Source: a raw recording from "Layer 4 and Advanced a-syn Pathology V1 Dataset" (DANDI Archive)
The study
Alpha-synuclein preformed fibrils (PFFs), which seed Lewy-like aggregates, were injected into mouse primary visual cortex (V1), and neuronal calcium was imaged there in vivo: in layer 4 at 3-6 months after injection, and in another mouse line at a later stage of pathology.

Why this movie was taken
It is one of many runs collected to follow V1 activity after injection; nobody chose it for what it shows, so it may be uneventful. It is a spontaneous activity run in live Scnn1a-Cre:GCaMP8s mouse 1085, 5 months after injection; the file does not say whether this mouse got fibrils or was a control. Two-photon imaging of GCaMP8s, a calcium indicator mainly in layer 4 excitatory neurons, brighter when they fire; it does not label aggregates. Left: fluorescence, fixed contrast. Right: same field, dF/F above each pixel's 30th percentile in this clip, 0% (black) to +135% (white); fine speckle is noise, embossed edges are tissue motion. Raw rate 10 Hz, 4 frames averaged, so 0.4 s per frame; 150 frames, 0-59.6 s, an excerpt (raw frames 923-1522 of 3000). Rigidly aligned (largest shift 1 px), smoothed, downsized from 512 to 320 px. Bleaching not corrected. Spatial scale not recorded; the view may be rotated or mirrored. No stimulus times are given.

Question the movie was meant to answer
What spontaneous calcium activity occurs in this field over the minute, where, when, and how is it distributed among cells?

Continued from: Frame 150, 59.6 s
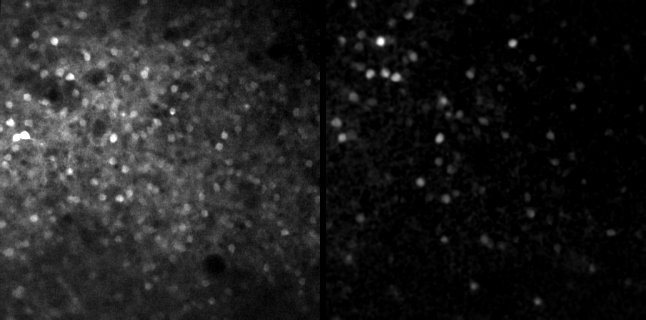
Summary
Layer 4 excitatory neurons receive thalamic input, excite one another and layer 2/3, and are held sparse by inhibition; GCaMP8s reports the calcium that enters as they spike. Here the number of clearly active neurons waxes and wanes over seconds. About 27-32 are active in the first two seconds, including a tight pair, and many drop out together by 4.4 s. A lull of 6-16 cells, slowly refilled after 11 s, follows. From 18.0 s a local cluster of five or six neurons beside a central one rises nearly together; it fades by about 20.0 s, but scattered recruits carry the population to its maximum of about 39 cells at 20.8 s. Activity stays moderate to 27 s, drops by half at 27.6 s and remains low to about 37 s. Several separated neurons step up together at 35.2 and 41.2 s, an edge group builds, and a second broad peak of 35 cells comes at 54.0 s. Smaller groups appear at 52.0 and about 58 s. Waning or renewed input, recurrent excitation, inhibition and arousal could all contribute, but none is visible separately.

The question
The movie answers the question partly. Activity is sparse at any instant and uneven: some neurons stay active for many seconds, others fire once or repeatedly, and most remain quiet. It is not independent: the active count, 6 to 39, varies about twice as much as when each cell's own activity is shifted at random in time. Onsets within a rise are mostly staggered, and there is no single field-wide volley. Active cells lean away from the later edge group at 0 s, cover most of the field at 20.8 s and are weighted toward that group's side at 48.4 and 59.6 s. Diffuse signal swells by up to about 20% almost everywhere, as at 8.0, 19.6 and 51.2 s. In-plane motion makes the embossing but not such brightening; neuropil, which is coherent over at least 200 micrometres in layer 2/3 (PMC5519560), axial motion or optical change could. Shared steps at 4.4, 27.6, 35.2 and 41.2 s come with changes in the fine pattern between cells, and three of them with sideways tissue movement, so a shifting focal plane may explain part of them. Frames of 0.4 s cannot resolve spikes or firing order, and the within-clip baseline hides steady firing. Treatment is unknown, so nothing bears on alpha-synuclein.

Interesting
First, distant neurons share slow swings in activity. This could mean fluctuating arousal or thalamic drive. I am fairly confident of the shared swings but not of their cause, because axial drift may add to them. Pupil and running records with volumetric drift correction would separate these.

Second, two touching neurons are strongly active together at 0 s, yet when one is strongly active again from 23.2 and from 54.8 s its partner stays near baseline. Shared drive to neighbours is probably intermittent and largely cell-specific. I am moderately confident; pairwise correlation against distance over the full run, with neuropil subtraction, would test it.

Third, the cluster at 18.4-18.8 s could be a recurrent ensemble, share thalamic input, or be the dense part of the broader rise around it. I am fairly confident of the event, but one occurrence does not establish an ensemble. One could look for recurrence against shuffled data, image faster, and silence thalamic axons or stimulate single members holographically.

